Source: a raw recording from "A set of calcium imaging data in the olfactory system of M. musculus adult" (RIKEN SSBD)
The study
In vivo two-photon GCaMP imaging of sensory neurons, their axon terminals in olfactory bulb glomeruli, and mitral/tufted cells. It compares activity during nasal airflow and during odors at several dilutions.

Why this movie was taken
It is one trial of a concentration series that also includes blank and benzaldehyde-mixture trials. A living, tracheotomized mouse receives artificial sniffing, one cycle per 0.6 s (inferred). GCaMP3 reports calcium in mitral/tufted cells (dendrites in glomeruli, inferred). The odor is a mixture containing valeraldehyde, 1:2700 (inferred from the file label; proportions unknown). Stimulus times are not recorded; onset near 55 s is inferred from other trials' signals, and offset is unknown. Both panels show the same 509 x 24 µm strip, 0.66 µm per pixel, enlarged 3x. Top: fluorescence in gray, lightly smoothed. Bottom: dF/F against the mean of 48-53 s, blurred by 4 µm: black no change, red +30%, yellow +80%, white +150% or more, blue -25%, cyan -50%. The 207 frames, each the mean of 3 scans, are 0.106 s apart and cover 48.0-69.8 s of a 73 s recording. There is no motion or bleaching correction, so drift or focus shifts can mimic signal.

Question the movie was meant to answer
Does fluorescence along the strip change around the inferred odor time or with the sniff cycle, and if so where, when and in which direction?

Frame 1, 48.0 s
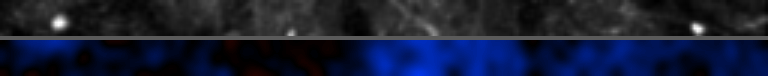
Mitral and tufted cells are the olfactory bulb's output neurons, and each typically sends one apical dendrite into a single glomerulus, where axons of sensory neurons sharing one odorant receptor converge. Glutamate from those axons depolarises the dendritic tuft and calcium enters, brightening GCaMP3, while local interneurons inhibit both the axon terminals and the tufts. In other work, nasal airflow alone can drive sensory neurons mechanically, so the tufts may follow the 0.6 s artificial sniff before any odor arrives. This trial asks how the valeraldehyde-containing mixture changes that ongoing activity, and whether glomeruli rise or fall differently.

The strip is long enough to cross several glomeruli: diffuse labelled neuropil is separated by darker gaps, probably glomerular borders or vessels, with a few thin processes and compact bright spots that could be cell bodies or dendrites cut in cross-section. About 7 s before the inferred odor onset, the tissue is not uniformly at rest. A roughly 100 µm stretch just past the middle, about the width of one or two glomeruli, sits clearly below its 48-53 s mean, with a weaker dip in the neighbouring third, while much of the other half is near baseline. These tufts are probably in a low-calcium moment between sniff-driven or spontaneous rises, but a single frame cannot rule out a focus shift.

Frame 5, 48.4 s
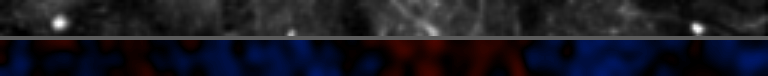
The tufts in the stretch just past the middle go through a quick calcium rise with no odor yet. From their low point at 48.0 s they return almost to their mean within 0.1 s, stand modestly above it, roughly 10-15%, at 48.2-48.3 s, and are already falling back by 48.4 s. The fine process and the diffuse neuropil around it brighten together, while the rise stops abruptly at the edges of this roughly 100 µm territory. That fits input shared by the dendrites of one or two glomeruli, and since the compact spots stay in place, a focus shift now looks less likely than the first frame allowed.

The rise and early decay would fit within one 0.6 s sniff, so airflow-driven sensory input, probably ended by inhibition and calcium clearance, is a good candidate, but one rise cannot show rhythm. The neighbouring glomeruli fluctuate only weakly and patchily, near the noise, suggesting weaker drive there.

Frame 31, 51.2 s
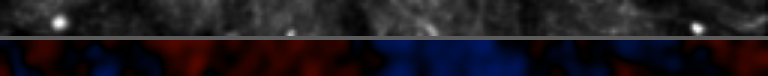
Without odor, the tufts just past the middle keep a steady rhythm. Their calcium peaks near 48.9, 49.5, 50.1 and 50.7 s, and after a low at 51.0 s it is climbing again at 51.2 s. Intervals close to 0.6 s match the artificial sniff, so airflow-driven sensory input is the best explanation. The level varies more than the timing: peaks run from about 5-7% above the mean to just below it, and troughs reach about 14% below it at 49.8 s, so slower changes in drive or local inhibition probably ride on the sniff input. The fine process dims and brightens with the surrounding neuropil, suggesting shared excitation.

The glomeruli share the rhythm but not its strength or exact timing. The near-side neighbour is already slightly raised at 51.1-51.2 s, about 0.1-0.2 s ahead of the central tufts, and the far flank makes its own rise of about 12% at 50.0 s, when the central tufts barely reach their mean. At 50.2 s the far end of the central territory is near its mean while the rest is low, hinting at two glomeruli. Such differences, with the compact spots steady, argue against a uniform focus shift, although the changes are small.

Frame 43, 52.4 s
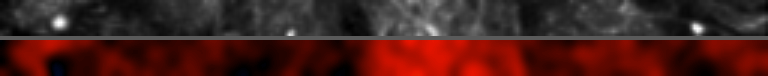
The tufts just past the middle now fire their strongest calcium rise so far, still over 2 s before the inferred odor onset. After a peak near their mean at 51.3 s and a low at 51.5-51.6 s they rise to about 10% at 51.9 s, sink slightly below their mean by 52.1 s, then jump to roughly 25% above it by 52.4 s, with process and neuropil brightening together.

These peaks are 0.6 s apart and fall on the grid the tufts have followed since 48.3 s, without a missed cycle. That strengthens the case for sniff-driven input, with response size rather than timing varying from sniff to sniff, probably through changes in excitability or inhibition.

The last rise also reaches the flanking neuropil, at about 10-13% in both flanks and more weakly in the near-side neighbour, suggesting drive shared by many glomeruli, perhaps airflow or a bulb-wide excitability swing. The compact spot near one end stays close to its mean, which argues against a uniform brightness change, though slight tissue movement could still contribute.

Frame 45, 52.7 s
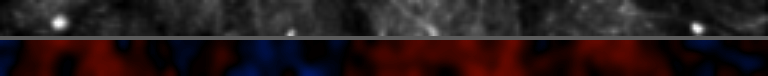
The tufts just past the middle are coming down from their strongest pre-odor rise, from about 25-30% above their mean at 52.4 s to under 20% at 52.6 s and roughly 10% by 52.7 s. The fine process dims with the surrounding neuropil, so the shared excitation has probably ended and calcium is being pumped out of the dendrites. GCaMP3 lags calcium, so firing probably stopped earlier, perhaps helped by local inhibition. Most of the rise and fall fits within one 0.6 s sniff, consistent with a brief airflow-driven burst.

The glomeruli do not recover together. The neighbouring neuropil on the near side is already at or slightly below its mean at 52.6 s, while the central tufts are still clearly raised and the far neighbour remains mildly raised through 52.7 s. This staggered return suggests that drive or inhibition differs between glomeruli, although the flanking changes are near noise. The compact spots hold their positions, giving no sign of sideways movement.

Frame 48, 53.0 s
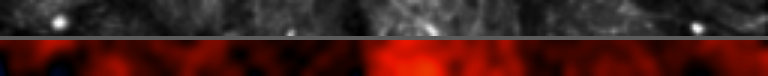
The tufts just past the middle fire again, 0.6 s after their last rise and still about 2 s before the inferred odor onset. Their calcium finishes falling to roughly its mean by 52.8 s, starts up at 52.9 s and reaches about 30-40% by 53.0 s in the most active part. Rises near 51.8, 52.4 and 53.0 s now make three successive cycles, each larger than the last, which strengthens the case for airflow-driven input. The growth could reflect rising excitability or waning inhibition, though an earlier odor arrival cannot be fully excluded.

The near half of this territory, with the fine process, responds most, while the far half reaches only about 15-20%. That supports two glomeruli, or two groups of tufts, with unequal drive. Flanking neuropil rises more weakly, and the far end is already up at 52.9 s, so the drive is probably widespread. The compact spots stay in place and near their means, arguing against a uniform brightness change.

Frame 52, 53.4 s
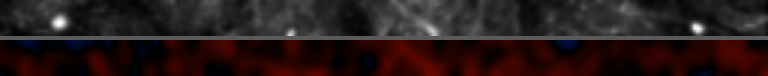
The tufts just past the middle end their third cycle, and the two halves of the territory differ in timing as well as strength. At 53.1 s the near half is already at its peak, while the far half is still climbing to about 22%. Both then fall to roughly 10% or less by 53.3 s, probably as excitation stops and calcium is cleared. That is quick for GCaMP3, so slight axial movement may add to the drop. The tufts level off slightly above their mean by 53.4 s instead of returning to the earlier lows, which suggests that calcium has not fully cleared between cycles or that background drive is higher.

The flanking neuropil on both sides also peaks near 53.1 s. The near-side neighbour, a roughly 75 µm stretch between the near flank and the central tufts, runs ahead of them. It peaked at about 7% at 52.9 s, is within a few percent of its mean from 53.1 to 53.3 s and is rising again by 53.4 s. It was similarly low at 52.0 and 52.7 s, so this is its ordinary trough, reached about 0.1-0.2 s before the central one. A shorter sensory delay or earlier local inhibition could set this lead.

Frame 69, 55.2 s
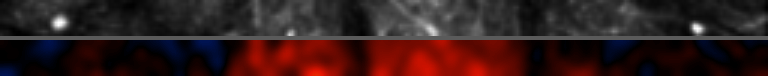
The tufts just past the middle and their near-side neighbour, which had stayed weak, now rise together, to about 15-20% above their means at 55.2 s, with patches near 25%. Until then the three preceding cycles were ordinary. Both outer flanks and the central tufts rose near 53.6, 54.3 and 54.8 s, with the far flank strongest at about 30% at 53.6 s, and the central tufts sank below their mean near 54.0 and 54.6 s. The near-side neighbour followed the same rhythm about 0.1 s ahead, never exceeding roughly 8%.

At 55.2 s the central tufts are high where a trough was due, while the flanks have fallen as usual. The neighbour is rising close to its usual phase, but has already doubled its earlier peaks. Odor input arriving in selected glomeruli is the likely cause, close to the inferred onset, and in a no-odor trial neither territory stood out at this time. The central rise is no greater than the spontaneous 53.0 s peak, so its timing and the neighbour's size are the evidence; repetition is needed.

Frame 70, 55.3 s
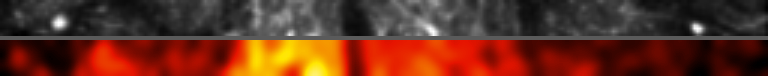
The near-side neighbour's tufts now respond far more strongly than in any earlier cycle, making odor-driven input near 55 s the best explanation. Within 0.1 s their calcium signal climbs from about 16% to roughly 65% above its mean, with patches above 80%. The neuropil brightens across the whole territory, as expected if many dendrites share one glomerulus's sensory axons. Convergent glutamate release probably drives a synchronous burst, with calcium entry outpacing local inhibition.

The ranking has reversed: the central tufts, which dominated before odor, about double, to nearly 40% in the near half and 27% in the far half, modestly above their earlier peaks. Odor tuning therefore seems to differ from sensitivity to airflow. The narrow gap between the two territories changes far less and the compact spots hold their positions, which argues against movement or a uniform brightness change.

The outer near flank also rises, to about 30-40% in one patch that had cycled only weakly before, so odor input probably reaches it too. The far flank reaches about 12%, on time and no larger than its usual sniff-driven peaks, so nothing yet shows that odor excites it.

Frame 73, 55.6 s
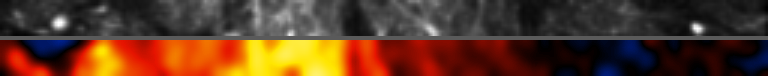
The odor response now separates into glomeruli that hold their calcium and glomeruli that lose it. The near-side neighbour's tufts reach roughly 80-90% above their mean by 55.4 s and stay near 80% through 55.6 s, so sensory input is probably still arriving, though slow GCaMP3 decay also prolongs the signal. The near flank joins them, in two parts: a broad stretch next to the neighbour jumps to about 45% and holds there, while a patch farther out crests near 80-90% at 55.4 s. Both are well above any pre-odor peak. Beyond that patch, neuropil beside the end spot has sunk slightly below its mean by 55.6 s.

The central tufts hold near 40% in the near half and 27% in the far half until 55.4 s, then both halves fall, to about 20% and 10% by 55.6 s, except beside the gap. The far flank passes its usual small peak at 55.3-55.4 s and declines to about its mean, as its cycle predicts. Lateral inhibition driven by the active glomeruli could shorten the central response, but weak odor tuning combined with normal sniff-phase decay explains it equally well. The compact spots stay in place, so movement is unlikely.

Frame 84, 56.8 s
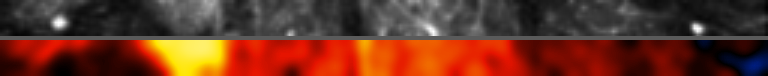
A second odor-responsive glomerulus is fully recruited about half a sniff after the first. Its tufts, a roughly 45 µm stretch just beyond the near-side neighbour, had held near 45% since 55.4 s and now climb to about 75% at 55.7 s and nearly 100% at 55.8 s. Diffuse neuropil brightens up to a sharp slanted border, so the near flank contains at least two units. This two-step recruitment probably reflects less sensitive receptors, a different mixture component, or excitation that builds over successive sniffs.

The new glomerulus is strongest near 56.0 and 56.5 s, and the near-side neighbour near 55.7 and 56.4 s, so both are probably driven once per sniff, about 0.1-0.2 s apart. The neighbour was near 40% at 56.2 s before returning to about 70%, so its fall to 30% by 56.8 s looks like another trough rather than adaptation. The outer patch, by contrast, decays steadily to below 10%, as if adapting.

The central tufts are lowest at 55.8 and 56.4-56.5 s, when the neighbour is high, and peak near 35% at 56.2 s and 43% at 56.8 s, so any inhibition there is phasic. The far flank stays at or slightly below its mean until 56.5 s. In a no-odor trial these two territories rose to about 50% at 55.7 s and 35% at 56.5 s respectively, so their activity need not be odor-driven, and odor may be delaying it through inhibition.

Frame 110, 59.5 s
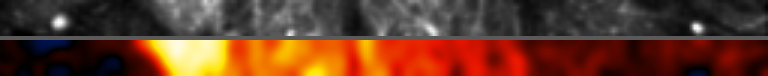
The odor response has become sustained and sniff-locked, with the glomeruli taking turns within each cycle. Tufts in the later-recruited glomerulus stay highest, swinging between about 75% and 110-120% above their mean every 0.6 s, so calcium never clears between sniffs and odor input probably continues with little adaptation. The near-side neighbour peaks at 60-70% about 0.1 s earlier in each sniff and falls to about 27% between peaks.

The central tufts run nearly opposite, lowest at about 25-35% when the neighbour is high and near 50-60% when it is low, peaking roughly 0.3 s after it. Before odor that lag was only about 0.1 s, so odor has pulled the two apart. Reciprocal inhibition could produce this alternation, but different delays of sensory input would do so too. The central peaks also grow from about 43% at 56.8 s to nearly 60% at 59.1 s.

The outermost near flank rises to about 17% by 57.4-58.0 s, then sinks to about its mean by 59.4 s, suggesting adaptation or inhibition. The far flank, including a thin process, rises every sniff, to about 25-35% near 57.3, 57.9 and 58.5 s and 17-20% afterwards. In a no-odor trial it rose at least as much over the same period, so airflow or residual odor could account for this.

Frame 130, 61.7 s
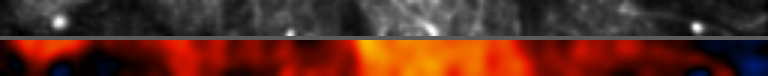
The odor-driven excitation in the near-side glomeruli collapses between 61.3 and 61.7 s, about 6.5 s after onset. The later-recruited tufts, whose peaks had eased from about 113% at 59.6 s to 100% at 60.7 s, reach only about 74% at 61.3 s and fall to 23%, while the near-side neighbour falls from about 58% to 14%. An ordinary trough cannot explain this, because at 59.9 s, three sniffs earlier and so at the same phase, they stood near 65% and 30%. The rate of fall is no faster than in earlier cycles; what is missing is the halt at the usual trough. The most likely cause is loss of effective odor input as the stimulus ends.

The central tufts do the reverse. As their neighbours decline they surge to about 75% in the near half at 61.5 s, their largest rise yet, and are still near 50% at 61.7 s. Release from inhibition could cause this, or a change in the stimulus itself. The outermost near flank rises too, to about 15% overall and more in one part. The far flank remains sniff-locked, peaking at 60.3, 60.9 and 61.4 s and rising to about 34% at the last.

At 61.3-61.4 s the neighbour and central tufts are both near 50-60%, so the alternation between them is not strict.

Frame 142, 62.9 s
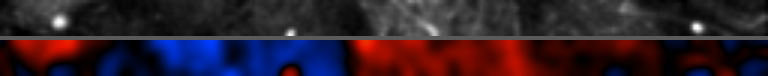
The two odor-activated glomeruli pass from excitation into suppression, which supports odor input having ended. Their tufts return to about their pre-odor mean by 61.9-62.0 s, dip below it at 62.1 s and sink steadily, by 62.9 s to roughly 16% below in the later-recruited glomerulus and 10% below in the near-side neighbour, with no clear sniff-locked rises. Falling below baseline implies that they held some calcium from airflow or spontaneous firing before odor. Adapted sensory axons, lasting inhibition or an after-hyperpolarisation could silence that activity. In other work, suppressed mitral/tufted calcium nearly always accompanied reduced glutamate input, with little evidence for lateral inhibition [PMC8059884].

The central tufts instead peak again at nearly 70% at 62.0 s, drop to about 38% at 62.3-62.4 s, recover to nearly 50% at 62.6 s, then fall to about 16%. Both outer flanks peak near 62.1 and 62.6-62.7 s, matching the pre-odor sniff grid, so airflow drive evidently continues. In a no-odor trial the same central tufts were back near their mean from 62.0 s, so this surplus follows odor; disinhibition or lingering odor could explain it. The sharp border and nearly steady compact spots make a uniform focus shift unlikely, though local axial drift remains possible.

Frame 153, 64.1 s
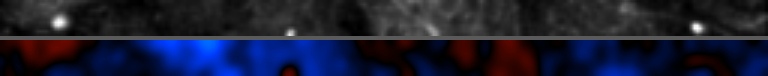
The two glomeruli that responded to odor stay suppressed while the rest of the strip returns to sniff-driven activity. The later-recruited tufts, which had the largest odor response, are now lowest, about 20% below their mean, and the near-side neighbour is about 12% below, with no clear sniff rises in either. The far flank rises to about 20-25% at 63.2-63.3 s and more weakly at 63.8-63.9 s, dipping to about its mean between, and the outermost near flank peaks at 63.3 and 63.9 s. Airflow drive therefore continues, but fails to excite the previously active glomeruli.

The central tufts follow similar cycles while their surplus fades, from about 23% at 63.3 s and 15% at 63.8 s to near their mean by 64.1 s, so the post-odor surge is ending. Because suppression persists as they quieten, adapted sensory axons or an after-hyperpolarisation become more likely than ongoing lateral inhibition from them, though inhibition can outlast its trigger. Small opposed changes at the compact spots suggest slight drift since baseline, which could alter the apparent depth. In a no-odor trial, however, both glomeruli stay within a few percent of their means at this time, so bleaching is not the cause.

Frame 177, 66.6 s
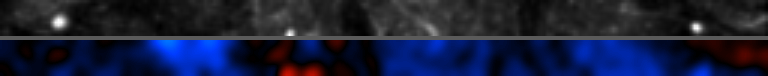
The less strongly odor-activated glomerulus begins to escape its post-odor suppression, while the stronger responder stays down. The near-side neighbour's tufts go from about 14% below their mean at 64.5 s, through a lift from 65.4 s that climbs in small sniff-spaced steps, to near it at 66.6 s, with neuropil beside the compact spot slightly above. The later-recruited tufts remain about 20% low and flat, so suppression outlasts odor longest where excitation was largest. That fits adapted sensory axons or a long after-hyperpolarisation, although local axial drift could alter its apparent depth.

The outermost flank is raised at 64.4, 65.1, 65.7 and 66.2 s and near or just below its mean between, matching the sniff grid. The central tufts follow similarly, but now sink 12-14% below their mean in troughs, so their post-odor surplus is gone, and the far flank also dips to about 16% below at 66.0 s. The neighbour's 66.6 s rise again leads the central tufts, as before odor. Central tufts were equally low at 65.4 s without freeing it, which argues against suppression by them alone, but one sniff cannot establish lasting recovery.

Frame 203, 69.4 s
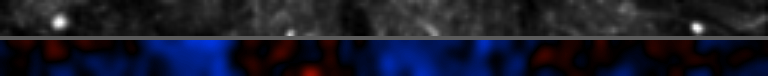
The near-side neighbour's tufts regain their pre-odor rhythm. Their calcium peaks once per sniff and each peak is higher, from about 2% above their mean at 66.8 s through 6% at 67.9 s to 11% at 69.2 s, with troughs within about 5% of the mean. Such stepwise growth suggests sensory drive recovering sniff by sniff. The outermost flank is raised at 66.9, 67.5, 68.0 and 68.7 s, on the 0.6 s grid, and the far flank swings from about 15% low at 68.4 s to its mean at 68.7 s and 5% above it at 69.3 s. Airflow drive therefore persists in every cycle, varying in size, with the neighbour again slightly ahead of the central tufts.

The later-recruited tufts remain suppressed but are lifting, from about 20% below their mean to 13-14% below, 8 s after their excitation collapsed. Such lasting suppression where excitation was largest still fits adapted axons or after-hyperpolarisation. The central tufts, which gave a smaller odor response, swing between about their mean and 18% below it, so slow axial drift or a general fall in excitability may contribute to the late deficits.

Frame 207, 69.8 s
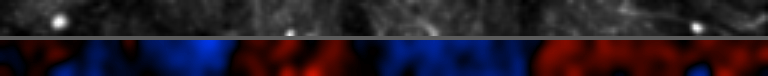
Nearly 15 s after the inferred odor onset, airflow still drives the glomeruli at different phases within one sniff. The near-side neighbour's tufts rise first, from about 2% at 69.4-69.5 s to about 10% above their mean at 69.7 s, with patches near 18%, turning down by 69.8 s. The far flank dips about 5% below its mean at 69.5-69.6 s, then climbs to about 10% above it by 69.8 s, close to the predicted peak, with its outer end leading. Different sensory delays or local inhibition could set this order.

The central tufts reach their low, about 17% below their mean, at 69.6 s and rebound to 8% below. They are still cycling, with swings only slightly smaller than in the first seconds of the movie, around a lower mean. The later-recruited tufts stay 11-14% low without a clear cycle, having regained some of their loss. Because other glomeruli rise above baseline, and in a no-odor trial this glomerulus ends near its mean, bleaching or a bulb-wide fall in excitability cannot alone explain its deficit. Lasting local suppression is more likely, although paired opposite changes beside the far compact spot show slight drift, under 1 µm. The movie ends with recovery incomplete.

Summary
Mitral and tufted cell dendrites gather sensory input in glomeruli, where local interneurons can restrain them; GCaMP3 reports the resulting calcium. Before odor, all territories rose and fell every 0.6 s, the central tufts most strongly, with growing peaks from 51.9 to 53.0 s. This fits drive by airflow. At 55.2-55.4 s the near-side neighbour, previously weak, rose to about 80% above its mean; a second glomerulus beyond it reached 45% at the same time and nearly 100% by 55.8 s. Both stayed raised for about 6 s with sniff-locked swings, the second peaking near 120%, while the central tufts grew more slowly to 50-60%. Excitation of the two responders collapsed between 61.3 and 61.7 s, probably as odor input ended, while the central tufts surged to about 75% at 61.5 s. Both responders then sank below their pre-odor mean, to about 20% and 14%. The neighbour was cycling around its mean again from 66.6 s; the second responder was still about 12% low at 69.8 s.

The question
Yes, with limits. Around the odor time fluorescence rises strongly in two adjacent near-side glomeruli from 55.2-55.8 s (55.6 s frame) and falls below baseline in both after about 62 s (62.9 s frame). A no-odor trial shows neither change in them, so these belong to the odor. The central tufts and far flank are less clear: without odor they also rise, by about 50% between 55.6 and 57.1 s, and stay raised until about 61.9 s, perhaps from a flow change or residual odor. The odor trial adds an earlier central burst, higher central activity from 57 s and the surge after 61.3 s. Sniff-locked change is clear before, during and after odor, at different phases in different glomeruli; sizes vary but the timing holds, although no sniff record exists. Sharp territorial borders and compact spots that shift by less than 1 µm argue against movement as the main cause. Unrecorded odor times, one trial per condition and slight drift limit the small late decreases.

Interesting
1. The strongest responder stayed 11-20% low for about 8 s after its excitation collapsed, while its neighbour recovered. The same glomerulus ended 15-18% low in three other odor trials but only 1% low without odor, so drift or bleaching is unlikely. At stronger valeraldehyde dilutions both responders fell below baseline within 2-4 s of onset, before the stimulus period appeared to end. Adapted axons, after-hyperpolarisation or inhibition could explain this; other work favours reduced glutamate input [PMC8059884]. Imaging axon terminals and tufts together would test it.

2. The near-side neighbour led the central tufts by about 0.1 s before and after odor, but by about 0.3 s, nearly opposite phase, during it. This could reflect concentration-dependent sensory delays or inhibition between glomeruli. I am fairly sure of the shift; cycle averages against recorded airflow, changed sniff rates and blocked inhibition would separate the causes.

3. The central tufts, dominant before odor, were outranked during it and surged as the two responders collapsed. Airflow sensitivity and odor tuning may differ, and the surge may be release from inhibition. I am fairly sure of the reversed ranking, but disinhibition is a guess, because these tufts also respond in the no-odor trial. Single odorants, a recorded flow trace and local GABA receptor block would test both ideas.

